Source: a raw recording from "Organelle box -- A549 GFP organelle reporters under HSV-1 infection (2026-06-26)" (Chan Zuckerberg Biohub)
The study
Live human A549 lung adenocarcinoma cells, each well carrying one GFP-tagged organelle marker, were left uninfected or infected with mCherry-tagged herpes simplex virus 1 (MOI 3) and imaged every 3 h on a spinning-disk confocal.

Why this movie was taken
It is one of 9 uninfected control fields (well A1) for the NPM1 marker, for comparison with 32 infected fields (wells B1, C1). It was not chosen for what it shows and may be uneventful; fields of one well may overlap. Four panels of one field: top left, GFP-NPM1 (nucleolus marker), maximum projection that may not span the whole cell depth; top right, label-free phase, one plane; bottom left, the virus's mCherry channel, one plane (no virus was added to this well); bottom right, Hoechst (DNA), one plane. 0.352 µm per pixel. Seven frames, 0 to 18 h after virus was added to the infected wells; cells can move, divide or detach unseen between frames. Contrast is fixed, gamma 0.7, and the brightest parts can saturate. Bleaching, drift and focus are not corrected.

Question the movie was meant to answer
Without virus, what do the NPM1 signal, nuclei and cells look like over 18 h, and does anything change?

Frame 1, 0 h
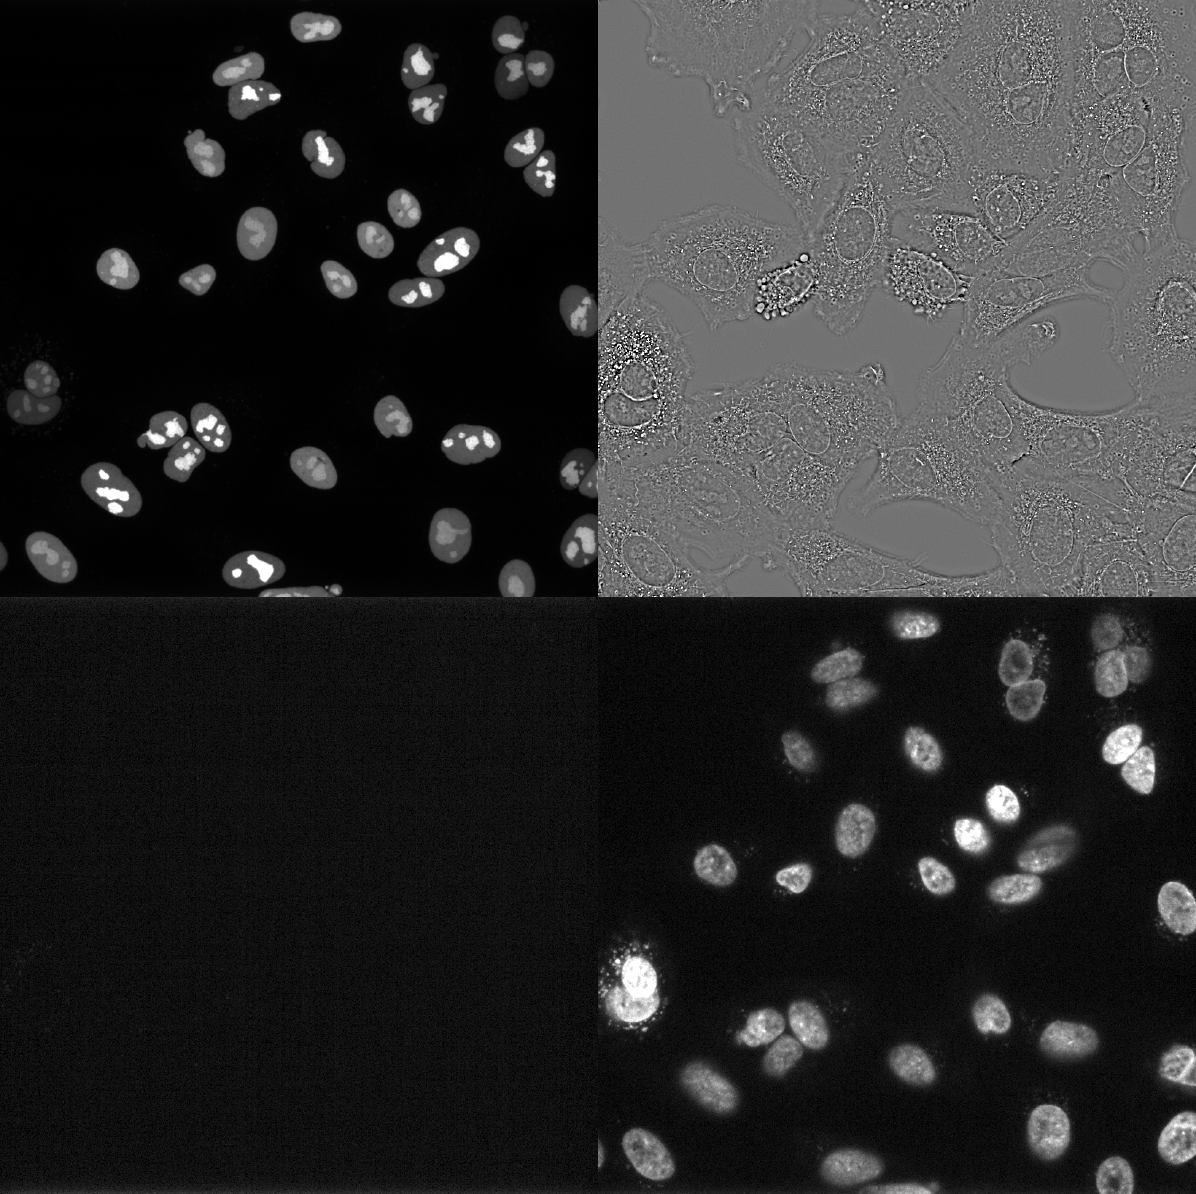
These A549 cells are in interphase and apparently making ribosomes, with intact nucleoli in essentially every nucleus. The nucleolus forms around active ribosomal DNA, where RNA polymerase I transcribes rRNA. From other work, NPM1 pentamers bind rRNA and arginine-rich proteins and condense into the outer granular component, where ribosomal subunits are assembled, while exchanging with the nucleoplasm. GFP-NPM1 shows both pools here: one to several compact, often lobed nucleoli, which probably reflect fusion of neighbouring nucleoli, within a dimmer nucleoplasm. Nucleolar brightness differs widely between cells, probably through reporter expression, and the brightest nucleoli may saturate.

HSV-1 remodels the nucleus and is known to disturb nucleoli, so these uninfected cells show what culture, growth and imaging do alone. The mCherry channel is essentially empty, as expected; a trace of puncta at the left edge coincides with a granular, apparently binucleate cell that has strong Hoechst, cytoplasmic Hoechst specks and weak NPM1, so autofluorescence is likely.

Most cells are spread in an incomplete monolayer with room to move and divide, and no condensed mitotic chromosomes are evident. Two compact cells with beaded margins may be retracting or stressed, yet their nuclei keep distinct nucleoli. A few nuclei have lobes or small blebs, so irregular nuclear shape already exists without virus.

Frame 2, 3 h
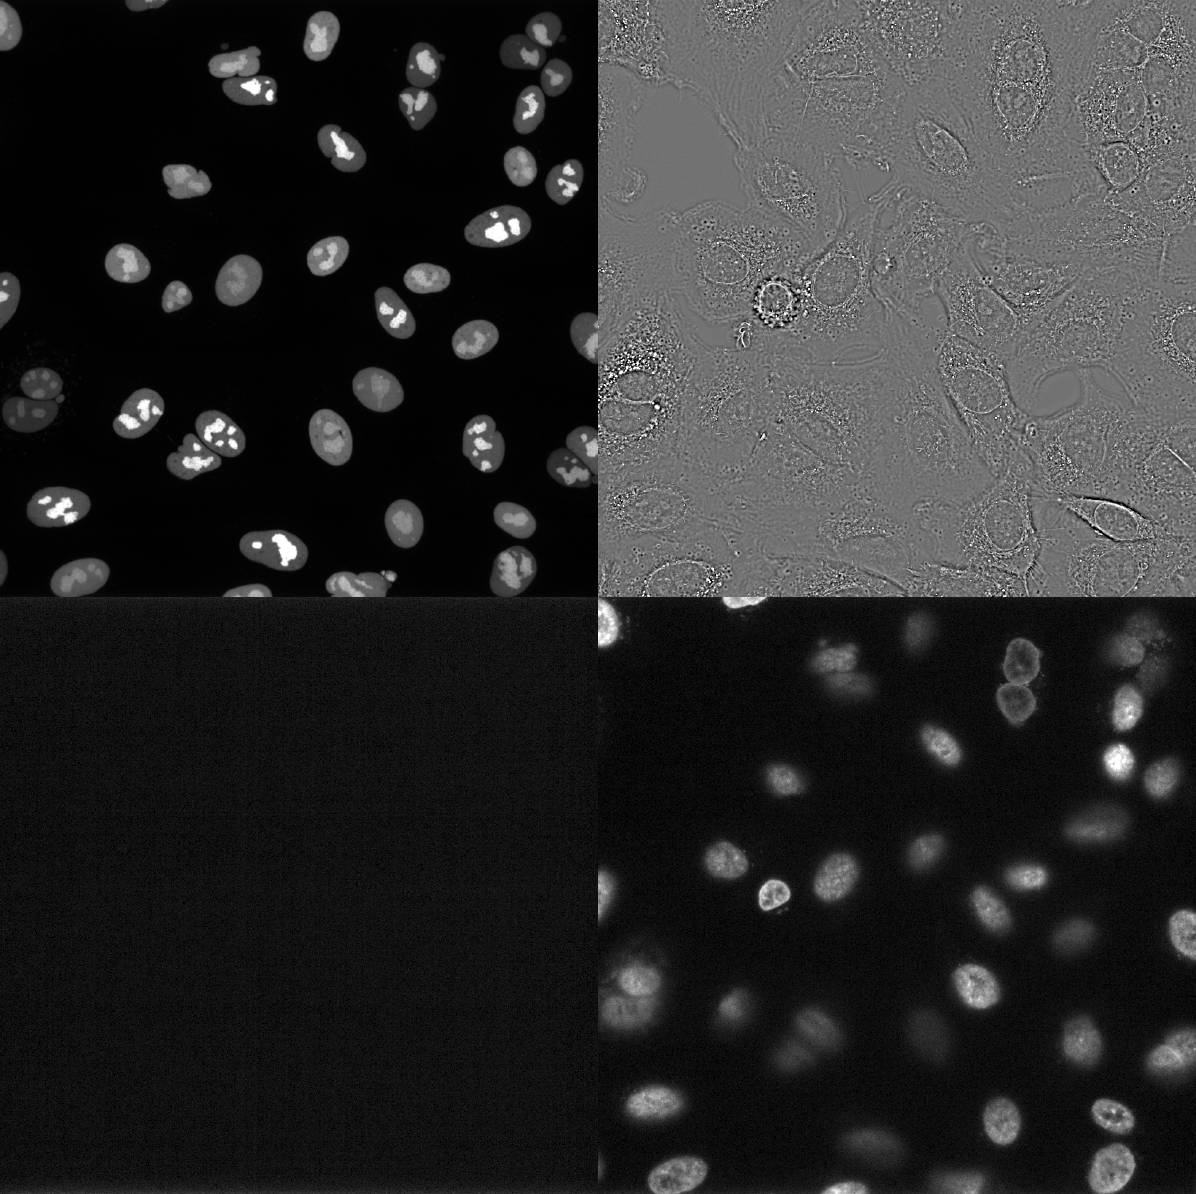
The uninfected cells are migrating and spreading into free space while their nucleoli stay assembled. Phase shows thin cell sheets now covering much of the open central and lower gaps. Neighbouring nuclei have shifted or separated; one of the crowded trio has moved away from the other two. Actin-driven protrusion and adhesion turnover probably drive this, as in other spreading epithelial cells.

NPM1 remains concentrated in compact, lobed nucleoli. The bottom nucleus keeps its small and large nucleoli, so nucleolar layout can persist for 3 h while cells move, consistent with continuing ribosome production, although NPM1 does not measure rRNA synthesis.

The two compact cells have diverged: one has rounded further but keeps an enclosed nucleus with nucleoli, arguing against mid-mitosis, while the other seems to have respread, suggesting reversible retraction. Many Hoechst nuclei blur while their NPM1 projections stay sharp, so focus, not DNA loss, explains the dimming. mCherry stays empty, and no division figure is visible.

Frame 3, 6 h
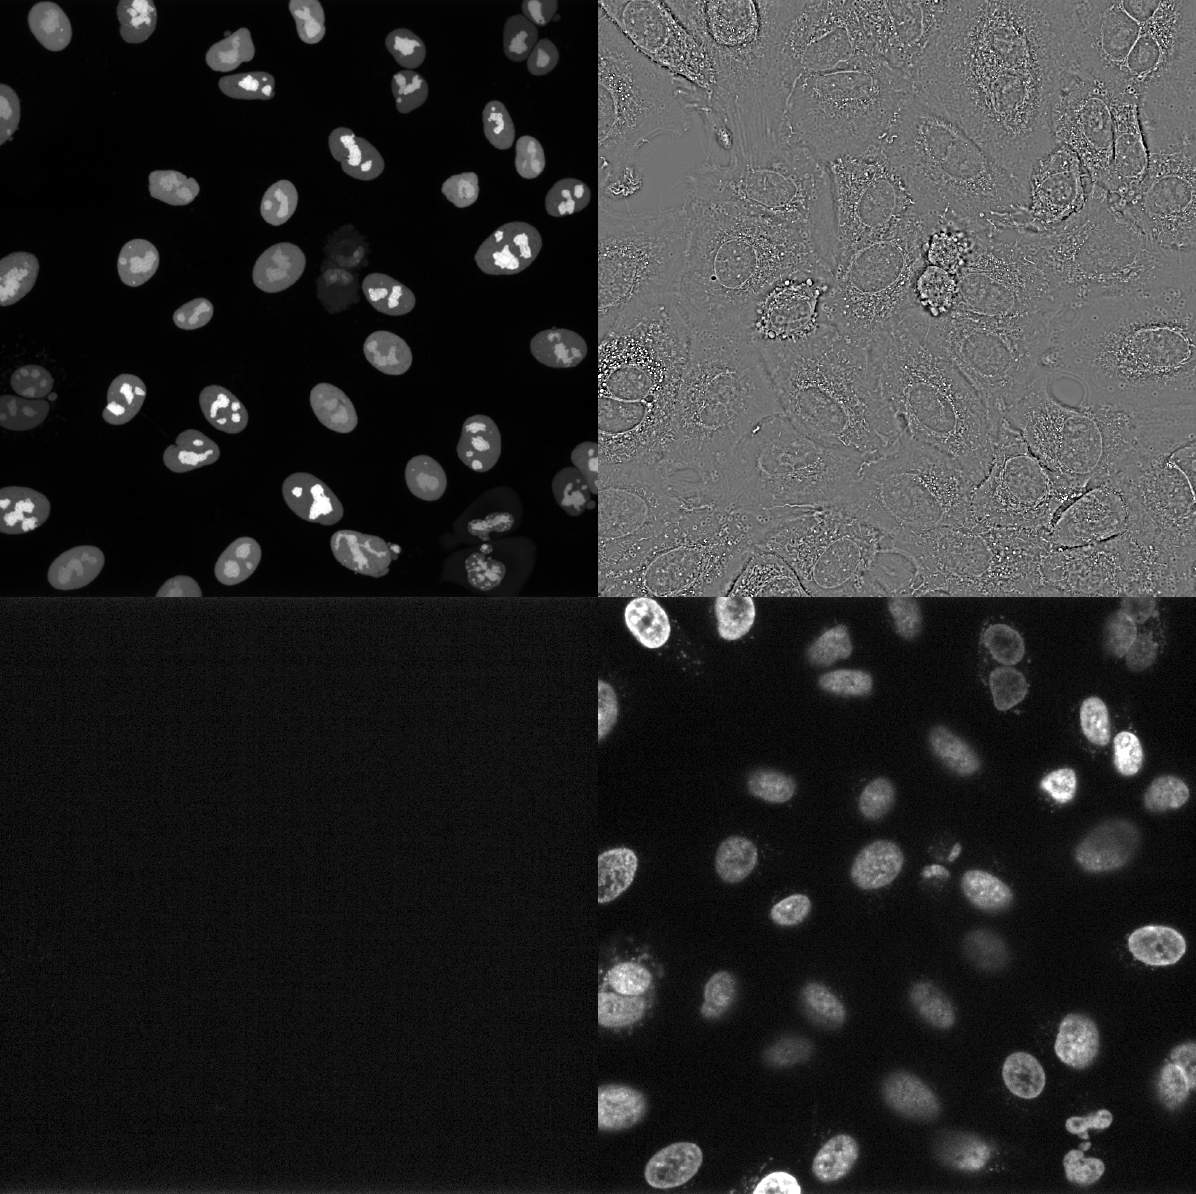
Uninfected cells are now dividing, which dismantles and rebuilds nucleoli without virus. At lower right, two daughters in late telophase or early G1 have small, irregular Hoechst-stained nuclei and are already flattening. Their GFP-NPM1 fills the cytoplasm as well as marking the chromatin, and one daughter holds many small foci, probably prenucleolar bodies. From other work, CDK1 shuts off rRNA transcription and releases NPM1 in mitosis, and falling CDK1 activity then lets NPM1 be reimported and nucleoli rebuilt. A Hoechst- and NPM1-positive fragment between the daughters suggests lagging chromatin, a possible micronucleus source.

In the centre, a pair of rounded, blebbing cells with diffuse NPM1 and small chromatin masses is probably finishing cytokinesis, when cortical blebbing is common; apoptosis remains possible until they respread or break up.

The cell that had rounded by 3 h has partly respread, and its nucleus keeps its nucleoli, so that retraction was reversible too. Other nuclei retain compact nucleoli and mCherry stays empty.

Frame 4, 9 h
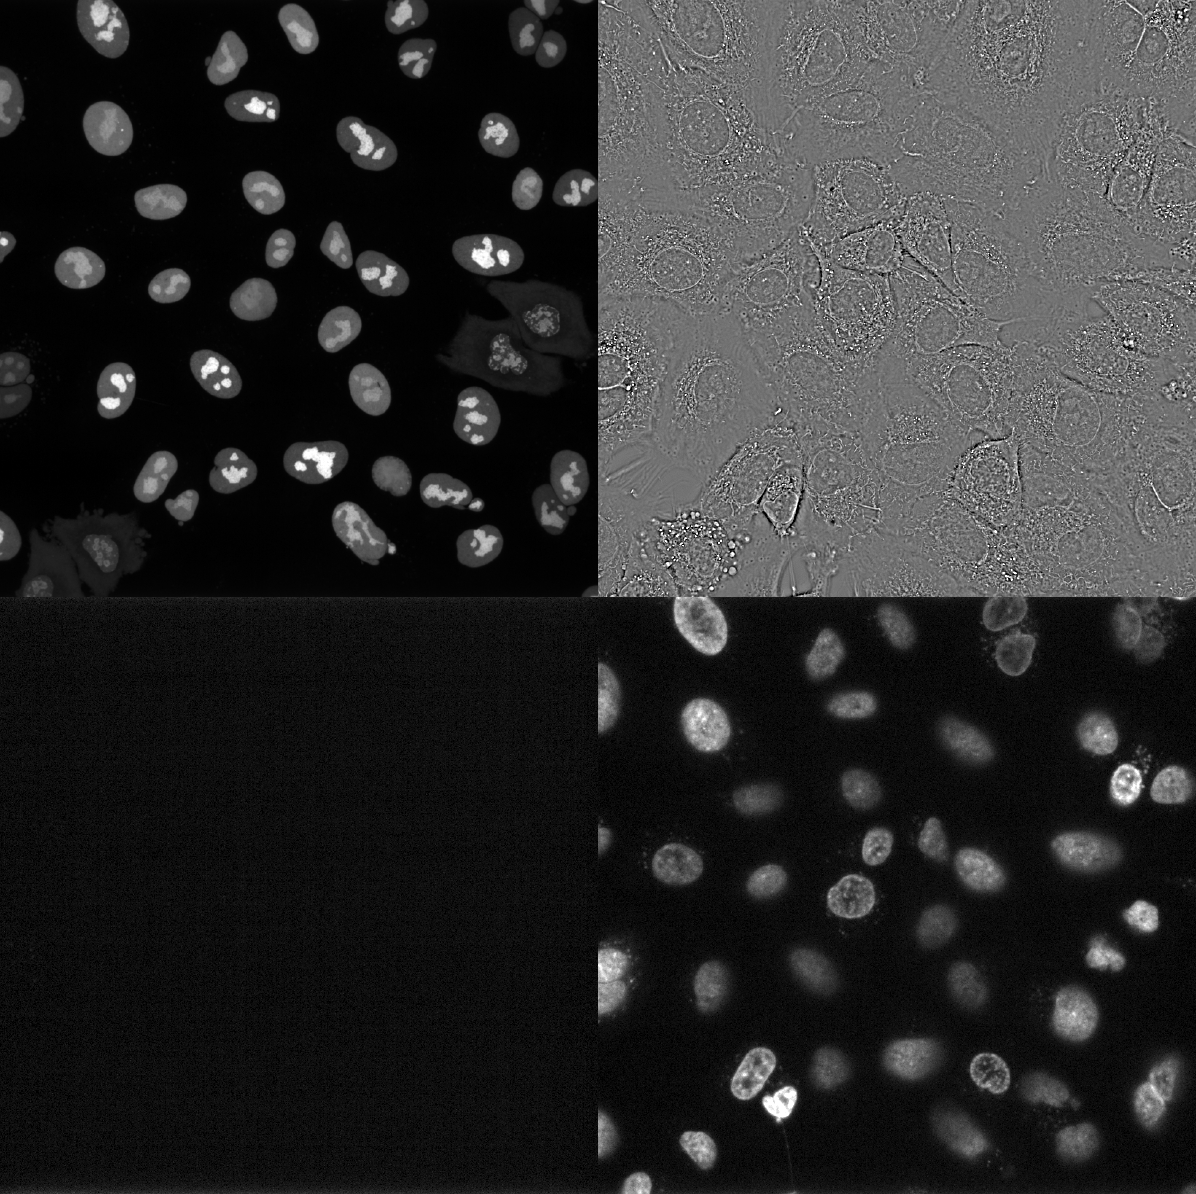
Nucleolar rebuilding has gone to completion within 3 h in the daughters seen at 6 h. The lower-right pair has cleared GFP-NPM1 from its cytoplasm, and its scattered foci have given way to large, lobed nucleoli in smooth nuclei, as expected when NPM1 is reimported and prenucleolar material gathers around active rDNA. The fragment between them now probably persists as a micronucleus beside one daughter, so uninfected cells can already produce NPM1-positive micronuclei.

The central blebbing pair has apparently respread as two small nuclei with compact nucleoli, which favours cytokinesis over apoptosis.

Two further pairs, at the right and lower left, are now leaving mitosis, with diffuse cytoplasmic NPM1 and many small nuclear foci. The nucleus that the right pair replaces still had nucleoli at 6 h, so its mitosis passed unseen between frames. One lower-left daughter still blebs while spreading. One compact cell nearby has bright Hoechst and a thin DNA-positive thread running to the lower edge, possibly a chromatin bridge, yet keeps a nucleolus.

Other cells are losing nucleoli rather than rebuilding them. Two nuclei, one central and one lower right of centre, have nearly uniform NPM1 and chromatin gathered at the rim, which suggests prophase, when rising CDK1 activity disperses nucleoli. Most other interphase nuclei keep compact nucleoli, and mCherry stays empty.

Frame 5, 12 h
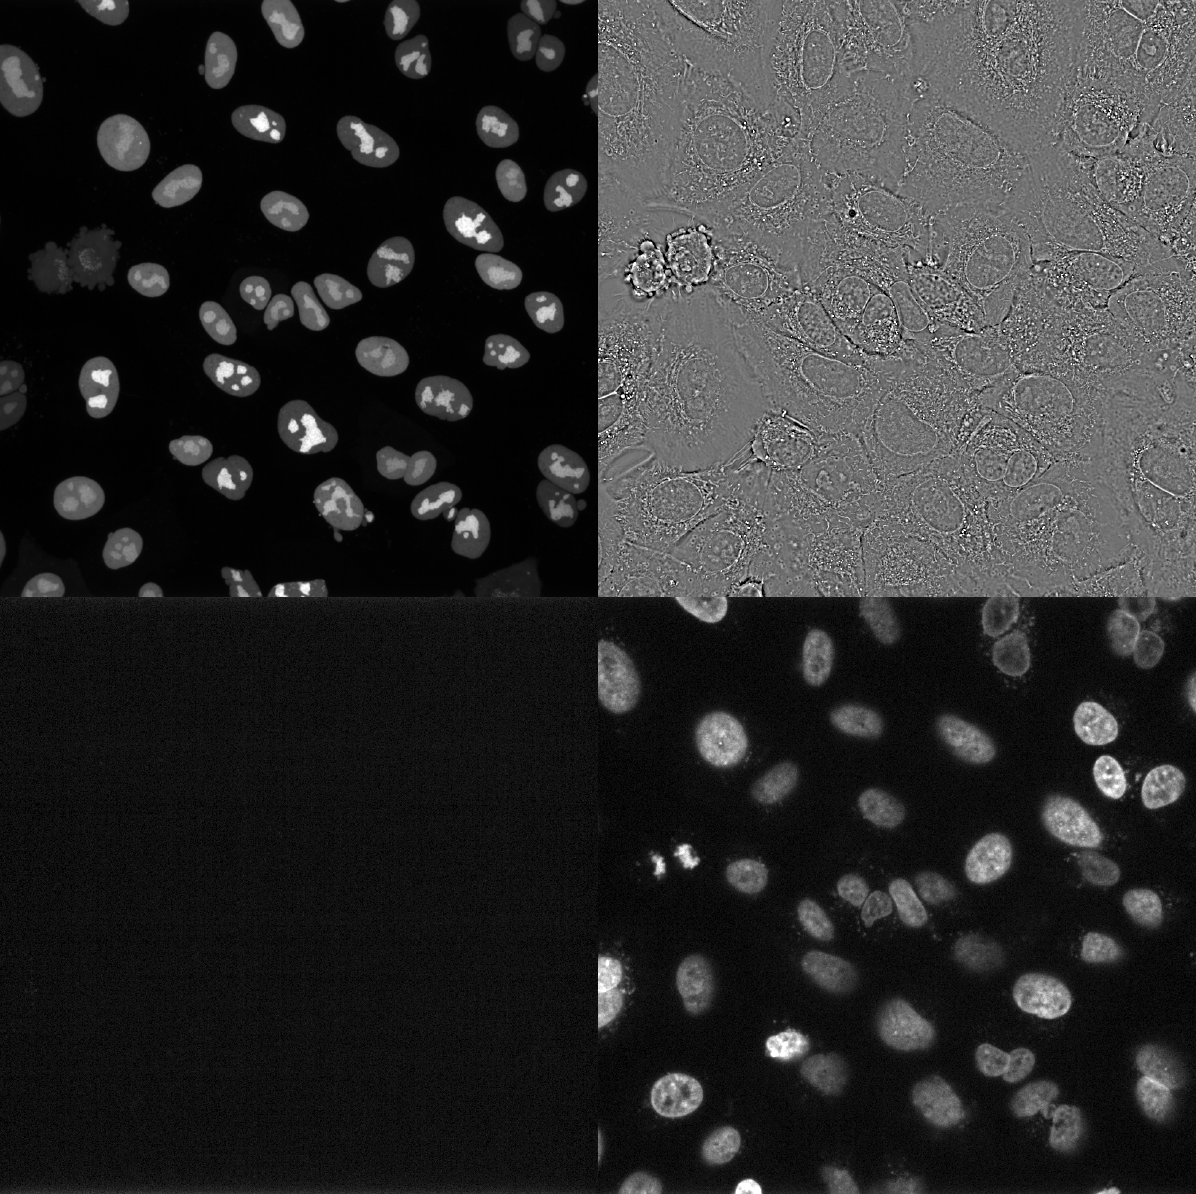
Division continues without virus, and nucleoli lost by 9 h have now been rebuilt. At 9 h, two nuclei, one central and one lower right of centre, had nearly uniform NPM1 and chromatin gathered at the rim. Each position now holds two small adjacent nuclei with compact nucleoli and only faint cytoplasmic NPM1. This supports prophase at 9 h and means that mitosis and most reassembly fit within 3 h.

The right and lower-left daughters have likewise turned scattered foci into fewer, larger nucleoli, with NPM1 returned to the nucleus. At the left, a nucleus that had nucleoli at 9 h has given way to a new blebbing pair with dense Hoechst masses and dispersed NPM1, probably in late anaphase or telophase. Some NPM1 outlines their chromatin; from other work, it joins the layer that Ki-67 assembles around mitotic chromosomes (PMC4032110). Another cell with cytoplasmic NPM1 is cut by the lower edge.

The micronucleus persists, and a neighbouring blebbed nucleus has gained a bud. Two compact nuclei with bright Hoechst are now in view, one at the lower edge. Either could be the bright-Hoechst cell of 9 h, or they may be sisters that its DNA thread once joined; neither shows a thread now, and the inner one keeps nucleoli. mCherry shows nothing beyond the faint granules of the binucleate cell at the left edge.

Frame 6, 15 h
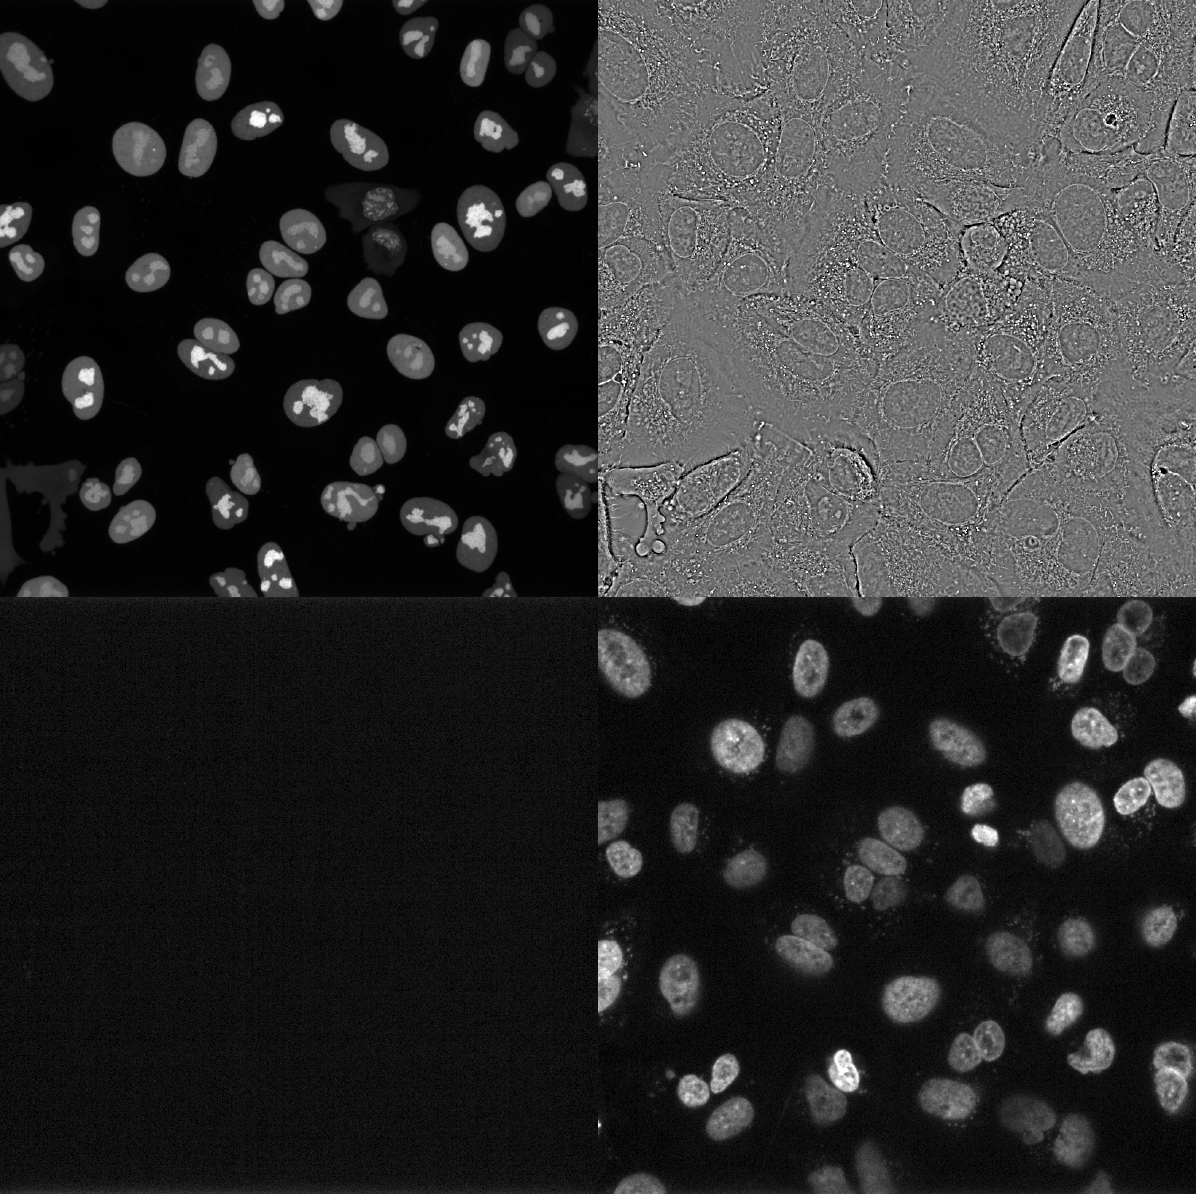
Unsynchronised division continues, and three mothers that still had nucleoli at 12 h have now passed through mitosis, so nucleolar loss, chromosome segregation and much of the rebuilding fit within 3 h. One, right of centre, appears to have become two daughters in telophase or early G1, with compact Hoechst masses, cytoplasmic GFP-NPM1 and many small nuclear foci. The other two, at lower left and lower right, have probably each given a pair of small nuclei with nuclear NPM1. The lower-right daughters' nucleoli remain fragmented, and one nucleus is deeply notched, probably because its envelope and nucleoli are still remodelling. A further cell cut by the upper right edge has cytoplasmic NPM1, nuclear foci and compact Hoechst, so it too is probably leaving mitosis.

The left blebbing pair has apparently respread with compact nucleoli, supporting telophase over death. A flat cell at the lower-left edge has cytoplasmic NPM1 and phase blebs. The part in view holds only a DNA- and NPM1-positive body about 3 to 5 µm across, much like a micronucleus. Any main nucleus would lie out of view, so mitotic exit and injury cannot be separated.

The micronucleus and the budded nucleus persist, and a bright-Hoechst nucleus, now bilobed, retains nucleoli. mCherry stays empty except for the binucleate cell's faint granules.

